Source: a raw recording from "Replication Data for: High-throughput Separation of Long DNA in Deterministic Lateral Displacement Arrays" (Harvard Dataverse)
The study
The authors pump purified, dye-stained DNA of several lengths through PDMS micropillar arrays (deterministic lateral displacement, a size-sorting method) and test how length, concentration, flow speed and array design affect its path. There are no cells; transport is passive.

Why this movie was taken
It is one of four 100x recordings of phage T4 DNA (166 kbp) at single-molecule dilution (0.01 µg/mL, 5x TE, 3% beta-mercaptoethanol, Pluronic), at 3.5, 20, 100 and 500 mbar, made to view individual molecules at different flow speeds. This is the 500 mbar one, about 4900 µm/s in the gaps, flow left to right. Grey is widefield fluorescence of YOYO-stained DNA; pillars are unstained (pitch about 18 µm, gaps 2.8 µm, row shift 1/50). Records disagree on where in the array it was filmed. The strip is 512 x 60 pixels, about 82 x 10 µm (0.16 µm/pixel, inferred). It has 600 frames, 4.9 ms apart (3.2 ms exposure), from 6.24 to 9.18 s of a 20 s recording, chosen for most passing DNA. Flow start is unknown. Flow covers over half a pitch per frame, so moving DNA is blurred and apparent pattern motion can be aliased. Frames are smoothed, with fixed contrast.

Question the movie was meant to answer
What shapes do individual long DNA molecules take while passing through the array at this flow speed?

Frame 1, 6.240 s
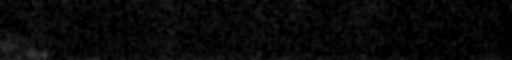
The system is T4 phage DNA, a single 166-kbp duplex per molecule, carried passively by buffer through a pillar array. At rest, thermal motion folds its contour of over 50 µm into a loose coil a few micrometres across, comparable to the 2.8 µm gaps. YOYO slides between the base pairs and fluoresces along the whole backbone, lengthening it somewhat. Bumping against the pillars can displace a large, compact coil sideways, but DNA is soft, so its effective size depends on its shape.

At about 4900 µm/s, shear in a gap is probably thousands per second, whereas in other work T4 DNA takes around a second to recoil. A molecule passes a pillar in milliseconds, so I expect stretching at one gap to persist into the next. The movie tests whether single molecules coil, extend or hook on pillars, at a dilution where they rarely meet.

For now almost no DNA occupies this stretch: the signal is near background, and the unstained pillars cannot be told from empty fluid. Only a faint diffuse patch at the upstream edge probably marks DNA, perhaps arriving, out of focus or adsorbed. A moving molecule smears up to 16 µm per exposure, so its shape cannot be read yet.

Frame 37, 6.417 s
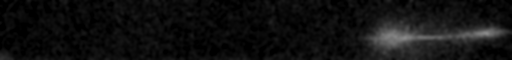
Flow is drawing T4 DNA out along its direction, and it carries straighter strands faster than bent ones. Each crosses the stretch in about 30 ms and can be followed: the last two move at 3.0-3.3 mm/s, nearly one pillar pitch between views. At that speed blur adds about 10 µm, so the current strand, 23 µm as seen, probably spans only 13-15 µm. Another moves as a unit about 50 µm long, so extension is real, but it carries more than twice the light of the current strand and may be two molecules in line. An early span over 60 µm combines several, because a straight strand entering behind a bent one then overtakes it.

The strands bend and brighten at the same sites, about one pitch apart, though the DNA differs. These are probably the widenings between gaps, where slowing fluid lets DNA spread and bunch before the next gap thins it. The current molecule fits: a diffuse upstream clump joined to a brighter downstream segment by a thin strand, suggesting uneven unravelling. No lasting hook on a pillar is evident. The faint initial patch moved on, so it was passing rather than adsorbed.

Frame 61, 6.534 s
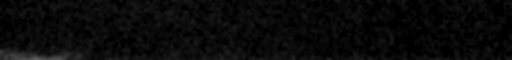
T4 DNA keeps crossing in the stretched, bent form, but these molecules are less drawn out. A bright strand and then a dimmer one can each be followed across the stretch at about 2.2 mm/s, slower than the straighter strands before them and well below gap speed. Each appears about 18 µm long when bent through a dip, and the dimmer one shortens to about 12 µm at the crests, so flow probably redraws it at every pillar, though faster blur in the dips adds to the contrast.

Each strand bends at sites in register with the earlier ones, one pitch apart, supporting pillar-shaped flow as the cause: the bends stay while the molecules move on.

Beside this path, DNA entering along the opposite side of the channel halts as an arch facing the first dip. It keeps its place for about 40 ms while main-path DNA moves some 10 µm every 5 ms, then brightens, shortens and slips off downstream. No arch appears at the next pillar, so a long strand sliding past is unlikely; it was probably held or greatly slowed against the pillar and may then have left between two pillars, though its ends are out of view. Now only a new strand on that side is visible, upstream.

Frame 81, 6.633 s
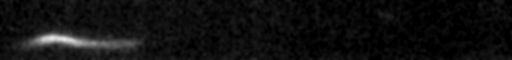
A T4 molecule, or a few travelling close together, crosses as a thin strand with loose clumps along it, about 47 µm long as seen at its fullest. It carries clearly more light than the single strands around it, so more than one molecule is likely. Its clumps lie one pitch apart and bulge up to about 6 µm sideways, wider than a gap. Its rear end advances at about 2.9 mm/s while the clumps recur at the crests, the tail shortens from about 20 to 9 µm and the rear clump brightens, probably because DNA arriving fast from a gap piles into slower fluid faster than it leaves. Stretching is therefore partly undone and redone at each pillar, by flow rather than slow elastic recoil.

The strand on the opposite side of the channel passes one pillar after another at about 1 mm/s, arched over each and shorter between them. Unlike the arch held earlier, it moves on steadily, though much more slowly than main-path DNA, as expected close to a wall. A faint spot also creeps in from the main path's outer side at a crest, taking about 25 ms to reach the flow.

The newest strand, bright and about 20 µm long, bends where the clumps formed but stays narrow, so unravelling differs between molecules.

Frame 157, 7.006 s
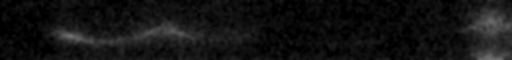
T4 DNA continues to cross in varied shapes, and molecules on different streamlines pass at different speeds. Bent strands of about 35-40 µm as seen move as units at 2.1-2.3 mm/s. A straighter, bright strand entering nearer mid-channel travels at about 3 mm/s and catches up with a bent one ahead of it within 20 ms. This is the profile expected of fluid slowed by the pillar walls, and it means that molecules which overlap in one view need not be connected.

One molecule is a loose mass about 4-5 µm across that thins into a downstream tail. Others bend over two or three successive sites one pitch apart, so if single they thread several gaps at once. The current strand, about 24 µm long, bends in the same register, so the path has stayed fixed for about 0.4 s while the DNA has changed. This supports bending along curved streamlines.

Shortly before, long strands ran along both sides of the channel together for some 40 ms. Two diffuse patches now lie at the downstream edge, one on each side; the more complete is only about 7 µm long, so it moved below about 2.2 mm/s during exposure. It is probably loosely coiled DNA in slower fluid, though defocus could broaden it.

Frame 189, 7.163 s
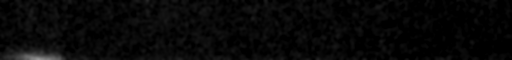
Flow through each constriction is probably drawing T4 DNA thin, and the wider space beyond lets it spread. One molecule spans about 21 µm with a broad upstream clump and a thin downstream strand, while another trails faintly over about 30 µm. Thin stretches fall where the main path dips; clumps fall at its crests one pitch apart, a pattern that recurs in different molecules.

The arched strands beside this path also recur one pitch apart, with crests facing the dips only about 2.7 µm away, roughly a gap width. I therefore revise "neighbouring path": these are probably streamlines along opposite walls of the same gap, converging there and separating beyond.

After a diffuse clump leaves, a narrow, almost straight strand crosses between the two paths at about 3.3 mm/s, clearly faster than the bent strands, as expected in mid-channel. Its apparent 13-15 µm is mostly blur, about 10 µm at that speed, and it carries only about a quarter of the light of the common strands, so it is probably a fairly compact fragment rather than stretched T4 DNA. Now a different molecule enters along the lower path; its visible 9 µm is within blur and partly out of view. No hook persists.

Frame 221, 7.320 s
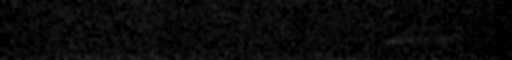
T4 DNA continues to cross as separate molecules, each probably thinned in the gaps and loosened in the slower widenings. One mass about 6 µm across trails a thin tail back toward the gap behind it, while another sends a tail downstream toward the next, about 21 µm long in all. Either the leading or trailing part can thus be drawn out, and the bulky parts again recur at the crest sites.

Early on, DNA on the opposite side of the channel is followed across the whole stretch at about 1.9 mm/s, arching over one pillar and slanting away beyond the gap to the next. It is a separate molecule, so streamlines that meet in a gap and part after it can carry different DNA side by side. DNA on the main path then spans about 61 µm, as several molecules.

A later chain reaches about 45-52 µm over several pitches. It moves together, but uneven brightness leaves one stretched molecule or two in line possible. Between these, a dim clump only 8-10 µm long crosses at about 3.3 mm/s; that length is within its blur, so it is probably compact. Now only a faint, thin strand of about 12 µm lies across a dip, perhaps a trailing end, a fragment or defocused DNA. No hook persists.

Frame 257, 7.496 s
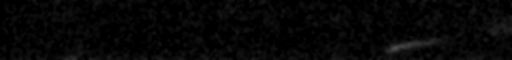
T4 DNA is again drawn thin within a constriction and left bulky on either side. After the faint strand clears, a short weak strand passes before a bright molecule appears. It is about 26 µm long as seen, with a clump 4 µm wide and 8 µm long behind, a smaller one ahead at the next crest one pitch away, and a narrow bridge through the dip. Its two ends have probably loosened in neighbouring widenings while its middle is pulled through the gap between.

This molecule can be followed for 30 ms at about 1.9 mm/s. Its visible length grows to about 35 µm while its total light stays nearly constant, so the same DNA is being drawn out and its clumps regather at each new crest. The 19 µm curve seen three pitches on is only its rear part, because the front has left the view.

Now a 9 µm strand slants across that same dip. It is the latest sight of a short molecule followed along the opposite half of the channel at about 2.8 mm/s, staying between the pillar rows as they slope gently across the view. Faint DNA at the downstream edge is another molecule in transit, not retained.

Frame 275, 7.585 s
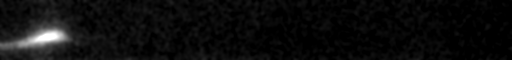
T4 DNA again alternates between drawn-out and gathered forms as it is carried from gap to gap. A strand entering upstream is followed about 15-20 ms later by DNA spanning about 50-55 µm as seen, including about 9 µm of blur. It thickens at crests one pitch apart and thins through the dips between. It carries nearly twice the light of the strands that preceded it, so it is probably two molecules in line, the dim rear segment perhaps belonging to the second. Its rear end advances at about 2.9 mm/s and its bright clump at about 2.3 mm/s, so DNA closes up from behind as its shape is reworked at each pillar. The stretch then empties, so nothing was left hooked.

The newest molecule is gathered at the first crest into a bright mass about 5 µm long, blunt in front, with a thin tail reaching back upstream out of view. So short a mass must have moved below about 1.5 mm/s during exposure, direct evidence of slowing in the widening. Its front has probably piled up there while its rear is still threading the gap, though overlapping molecules remain possible.

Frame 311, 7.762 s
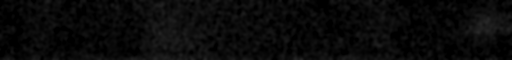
T4 DNA passes as a bright, extended train followed by sparser, looser material, and the stretch then nearly clears, so nothing bright stayed hooked. The blunt mass moves on at about 2.4 mm/s, appearing as a narrow curve in the dips and a clump at the crests, and leaves within about 30 ms. The DNA spanning roughly 50 µm behind it, thick at the first crest and thinned through the dips, is new and consists of at least two molecules that entered one after the other. Another 30 ms on, only dimmer strands remain, one about 28 µm long upstream and one curving through a downstream dip.

Later, a loose clump leads into two strands up to about 3 µm apart, one sharp and straight, one bent. The straight one runs at about 3.3 mm/s and draws ahead of the bent one at about 2.3 mm/s, so they are probably two molecules on different streamlines, although the arms of one folded molecule could also shear apart. A hook around a pillar is unlikely, since its arms should lie about 15 µm apart, the pillar width implied by the pitch and gap.

Now a faint patch at the downstream crest is probably the tail of the last dim strand, loosely coiled or out of focus.

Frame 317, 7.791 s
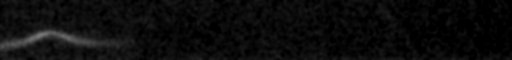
Flow carries the last dim DNA away and a new T4 molecule in, its front apparently thinning as it reaches the first constriction. The downstream patch is gone in under 5 ms, so it was passing rather than stuck. A second haze, barely above background, seems to advance from mid-strip to the exit over about 20 ms, averaging roughly 2.6 mm/s; it was probably defocused or loosely coiled DNA.

After a near-empty gap, a blunt, fairly broad strand reaches 8-9 µm into view. About 5 ms later DNA extends to roughly 21 µm, curving over the crest and fading toward the dip. If this is one molecule, its front advanced about 2.6 mm/s, close to earlier estimates but over less than a pitch, so with less aliasing. The fading tip probably combines drawn-out DNA with faster-flow blur.

At the crest, the DNA first lay about 1.3 µm to one side, then became narrower and brighter. Successive segments therefore need not follow exactly one streamline, as I had implied, though a second molecule is possible.

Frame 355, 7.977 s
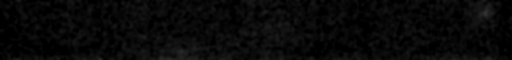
T4 DNA again passes in contrasting shapes, thinned through the gaps and gathered between them. The entering molecule is followed across the stretch: its front advances at about 1.9 mm/s, its rear at about 2.3 mm/s, so it shortens from about 43 to 34 µm as seen while the rear stays bright and blunt. It is probably closing up from behind as it leaves.

Roughly 35 ms on, DNA about 25-32 µm long joins a loose clump to a very bright one at the next crest and moves on at about 2.2 mm/s. Unequal clumps suggest mass distributed unevenly, though its light allows two molecules. These molecules nearly share a track through the dip but lie about 1 µm apart at the crest, supporting streamlines that converge in the gap and spread beyond.

Later DNA spans roughly 64 µm or more, as several molecules. Meanwhile a spot about 2 µm across comes in from the outer side of the third crest, where successive pillars leave a slot, and takes about 25 ms to cover 3-4 µm before the flow sweeps it on. It is probably compact DNA entering from the next channel through nearly still fluid. A similar faint body passes from the fourth crest toward the last. Now only that haze and another beside the main path remain, so no bright hook was retained.

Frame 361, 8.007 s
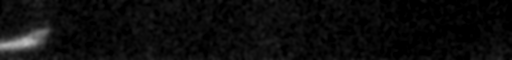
The remaining haze is DNA in transit. Beside the main path it advances about 47 µm in 25 ms, averaging roughly 1.9 mm/s, close to the earlier estimates for DNA near a wall. The patch near the downstream crest slips out of view in about 10 ms, so neither was adsorbed or hooked.

This dim DNA seems to alternate between a rounded haze, recurring about one pitch apart every 10 ms, and a thinner, flatter streak in between. That would fit a molecule drawn thin at each gap and loosened in each widening, although the signal is barely above background and some contrast could come from speed-dependent blur. It may be loosely coiled, defocused or a fragment.

A bright T4 molecule then enters, slanting across the flow, with 8 µm in view. Its front splits into a blunt, brighter part and a fainter tip ahead, probably a folded leading end or segments on diverging streamlines. Two molecules are also possible, and its visible length is within blur.

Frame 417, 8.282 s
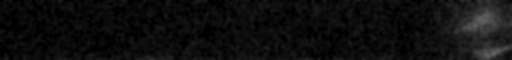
Flow is loading T4 DNA unevenly along its length: gathered in the widenings, thinned through the gaps. After a short strand, a loose mass about 5 µm wide thins into a downstream tail. DNA then spans about 55 µm, with clumps roughly one pitch apart joined by thin bridges; it carries well over the light of a common strand, so several molecules in line are likely.

Next, clear breaks separate three lengths of DNA. The middle one is followed at about 2.1 mm/s and lengthens from about 19 to 26 µm. Evenly narrow in one view, it was a blunt mass at the first crest 15 ms before and shows a bright knob at its rear end at the next crests, so its even shape is momentary.

A spot about 2 µm across moves in from the outer side of the fourth crest, covering some 3 µm in 25 ms before the flow carries it off. It is probably compact DNA drifting through the slot between two successive pillars into this channel, at about 0.1 mm/s.

Now a loose patch at the downstream crest and a bent strand beside it lie about 5 µm apart. They have crossed side by side for about 25 ms, meeting near the gaps and parting beyond, so they are two molecules or one astride the channel. This supports paths that converge in the gap.

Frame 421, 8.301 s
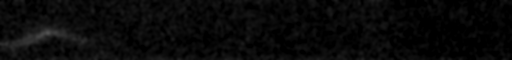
T4 DNA leaves one widening and enters another, both times apparently slower than its average passage through the array. The rear of the loose downstream patch shifts roughly 6 µm in 5 ms, and both the patch and the strand beside it are gone within 10 ms, so neither was hooked or adsorbed.

After a nearly empty gap, a dim, narrow T4 strand enters upstream. Its front moves from about 8.5 to 14 µm into view in 5 ms, rounding the first crest and bending toward the dip. Both displacements give about 1.1-1.2 mm/s, roughly half or less of the 1.9-3.3 mm/s averaged over whole pitches, which supports slowing in the widenings, though faint edges make this approximate and a second molecule is possible.

At that speed, exposure blur would be only about 4 µm, so the strand is probably truly extended. It brightens at the crest without bunching, while its thin tip fades ahead, and its rear remains out of view.

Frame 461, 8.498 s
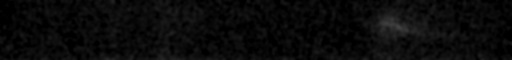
T4 DNA shows both extremes of shape here, from widely drawn-out molecules to compact bodies. First, two strands about 4 µm apart at a downstream crest converge toward the gaps on either side, again fitting streamlines that open in the widening. DNA then spans about 54 µm over three crests; its central clump encloses a fork, probably folds or overlapping molecules. The brighter mass at that crest about 35 ms later is new DNA, followed in from upstream at about 2.7 mm/s.

A compact body then travels close along the upper pillars at about 1.4 mm/s. It is about 4 µm long at each crest, where it advances only 2-4 µm in 5 ms, and a dimmer streak of 7-8 µm in the gaps, where it moves 7-9 µm. Fluid therefore does slow in the widenings, most near the pillars. Carrying about a tenth of a common strand's light, it is probably a fragment rather than coiled T4 DNA.

A very bright arc on the opposite pillar stays there for about 20 ms, brightening as its rear draws in, then slips off without appearing on the next pillar. It was probably held or slowed against the wall and may have left the channel there. Now a second, looser body on the main path slants from a crest.

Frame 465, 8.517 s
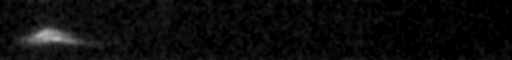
The T4 DNA gathers in the widening while both ends stay drawn out. The faint patch leaves first: it moves about 14 µm in 5 ms, near 2.8 mm/s, and rounds from a slanted streak into a haze about 6 µm across. It is nearly gone 5 ms later, so it was in transit, probably loosely coiled or defocused.

A new molecule then enters as a narrow strand with about 7 µm in view. Within 5 ms DNA spans about 14 µm, brightening and broadening to roughly 3 µm at the first crest, with thin tapers toward the gaps on either side. If it is one whole molecule, only a fifth of its stained contour is spanned, so it is probably folded; a brighter patch on one flank fits overlapping segments, though a second molecule is possible.

The front advances about 2 mm/s here, against the 1.1 mm/s measured earlier at this crest. Slowing in the widening therefore probably varies with streamline, or unfolding pushed this tip ahead.

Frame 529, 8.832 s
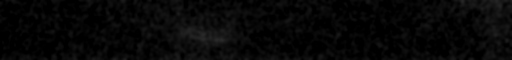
T4 DNA still gathers in widenings and thins through gaps, but compact bodies also enter the channel sideways, through the slots between successive pillars of one row. The clearest is a very bright body about 3 µm across in the first slot. It creeps in at about 0.1 mm/s, at least twentyfold slower than most DNA in the channel. As it nears the stream, a thin thread is drawn out ahead of it, from about 2 to 9 µm in 20 ms, so flow pulls DNA off a coil that is still in nearly still fluid. The body is then swept through the gap as a streak, regathers at the second crest, and travels on at about 1.2 mm/s, compact at crests and drawn out between them. When spread it carries about half the light of a common strand, so it is more probably one molecule or a large fragment than a clump.

Fainter bodies come in similarly through the first and fourth slots. Objects below an array's critical size cross its rows in a zigzag (PMC10043002), so these are probably crossings between channels rather than adsorption.

On the main path, similar clumps at the second crest belong to different molecules, and DNA spanning about 53 µm is probably several in line. Now only faint haze remains.

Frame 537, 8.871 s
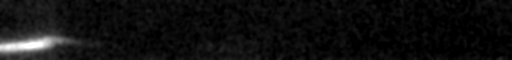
Flow reshapes one dim DNA mass at each pillar, and another small amount probably lingers in slow fluid. The dim DNA advances about 46 µm in 25 ms, near 1.9 mm/s. It is a flat streak about 8 µm long when low, toward the dips, and a rounder haze 5-6 µm across at the crests, about one pitch apart. This repeats the cycle I described at 8.007 s, making chance fluctuation less likely, though speed-dependent blur still contributes.

A fainter patch stays within 2-3 µm on the outer side of the last crest for about 35 ms before vanishing. It may be DNA briefly held in a sheltered pocket or at a pillar, although it is cut off by the view and could be successive molecules.

A bright T4 strand then enters, preceded by a faint tip that advances roughly 12 µm in 5 ms, about 2.4 mm/s if the same molecule. Its dense, narrow part ends near the first crest, while a thin leading end is probably being drawn toward the dip. Its rear remains out of view.

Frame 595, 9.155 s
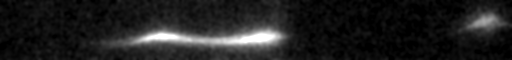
T4 DNA is again gathered in the widenings and thinned through the gaps, but different molecules are deformed to very different degrees. A bright mass about 8 µm long sits at the first crest while a dim strand at least 37 µm long follows two downstream dips. The mass is then followed at about 2.5 mm/s, opening to 15-18 µm and closing again, so its compact form was momentary. Later, a nearly straight molecule of about 26 µm carries a clump with thin ends both ways.

A bright spot under 4 µm long follows the pillars on the first crest's outer side, taking about 15 ms to round it at roughly 0.5 mm/s. It is then drawn into a streak through the next gap and travels the whole stretch at about 1.2 mm/s, short again near each crest. This is slow flow near the wall, not adsorption; its light is about a tenth of a common strand's, so it is probably a fragment. A short strand about 4 µm to the opposite side moves at about 3 mm/s, so speed depends strongly on position across the channel.

Now DNA spans about 31 µm, thick at two successive crests, bridged through the dip, and blunt in front, probably bunched there as flow slows. It moves as a unit but carries over twice the light of common strands, so it may be two molecules. A looser clump leads it downstream; no lasting hook is evident.

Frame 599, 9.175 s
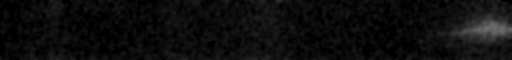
Flow carries the two-clump DNA through the array while redistributing it along its length. The two thickened parts and their bridge move together, as one molecule would, but their light is over twice that of common strands, so two molecules travelling together remain likely. The rear end advances about 56 µm in 20 ms, averaging roughly 2.8 mm/s, between the slower bent strands and the fastest mid-channel ones, so speed varies with streamline.

The DNA lengthens modestly, from about 31 to 34 µm as seen. Blur at this speed adds about 9 µm, so it probably spans 22-26 µm, nearer a third than half of one stained contour. Its blunt, bright front thins into a narrow leading strand within 10 ms, so that bunching was transient. Meanwhile its thin tail gathers into a loose, dim clump at a crest, while the brightest DNA lies about one pitch ahead. Because it moves a little under one pitch between views, different segments occupy each crest: the widenings probably impose the repeated outline as DNA slides through it.

Now only the dim rear remains near the downstream crest, still leaving; nothing stayed hooked upstream.

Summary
Pressure-driven flow carries T4 DNA between pillar rows and reshapes it on the way; the DNA itself is passive. The stretch starts almost empty (6.240 s). Separate molecules then cross, mostly along one wavy path that dips at the gaps and crests at the widenings one pitch apart. Averaged over the movie, two to three times more DNA light lies at crests than at dips, as expected if DNA slows and bunches there. Molecules can be followed from view to view. Most move at 1.9-3.3 mm/s, the straight mid-channel ones fastest (7.12 s), while bodies along the pillars average 1.2-1.4 mm/s (8.45, 9.02 s). Common strands look 20-38 µm long, of which blur is 6-10 µm, and clumps and bridges re-form at each pillar within milliseconds (7.41-7.44 s). Longer or brighter DNA, including that at 9.155-9.175 s, carries 1.5-2.5 times the light and is probably often two or more molecules. Arches stay on a lower pillar for about 40 ms (6.45 s) and 20 ms (8.46 s), then leave. Compact bodies drift in through the slots between pillars, most clearly at 8.70-8.75 s, where flow draws a thread from one. The pillars are invisible here; slower movies with visible pillars show the same layout.

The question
The movie answers this partly. Long DNA mostly passes as flow-aligned, bent strands, unevenly stretched into clumps joined by thin bridges. Clear examples are at 7.41-7.44 s (26 lengthening to 35 µm as seen, clumps and a bridge), 7.585 s (a blunt mass with a thin tail), 7.791 s (a curved strand) and 8.22-8.24 s (a clump drawn out to about 26 µm). After allowing for blur, common strands span about 10-30 µm, up to somewhat under half the stained contour. The same molecule can look compact at a crest and narrow in the next gap, so a single view does not define its shape. No lasting hook was seen, only brief holds on a pillar. Short fast strands such as those at 7.12 s are mostly blur, dim patches such as 8.498 s may be defocused, and fine folds are unresolved.

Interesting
First, DNA differs widely in light as well as shape, from bodies with a tenth of a common strand's light to trains with over twice it. Part of the shape variety therefore probably comes from fragments and overlapping molecules, and part from starting folds. I am fairly sure of the variety, less of its causes. Length-checked T4 DNA with sub-millisecond exposures would separate them.

Second, clumps recur at crests while DNA slides through them. Slow bodies near the pillars show the cause directly, advancing 2-4 µm in 5 ms at a crest and 7-9 µm through a gap. The fastest strands move nearly one pitch between views, which exaggerates the regularity. Effective size may thus change at every pillar. Tracer beads and faster imaging would test it.

Third, compact bodies enter through the slots at about 0.1 mm/s (8.70 s, and fainter ones near 7.93 and 8.06 s), and DNA held on a lower pillar vanishes without reaching the next one. DNA may therefore cross between channels at this speed, which would affect sorting. I am confident of the entries, but not that DNA also leaves. A wider view could count crossings in each direction across flow speeds.

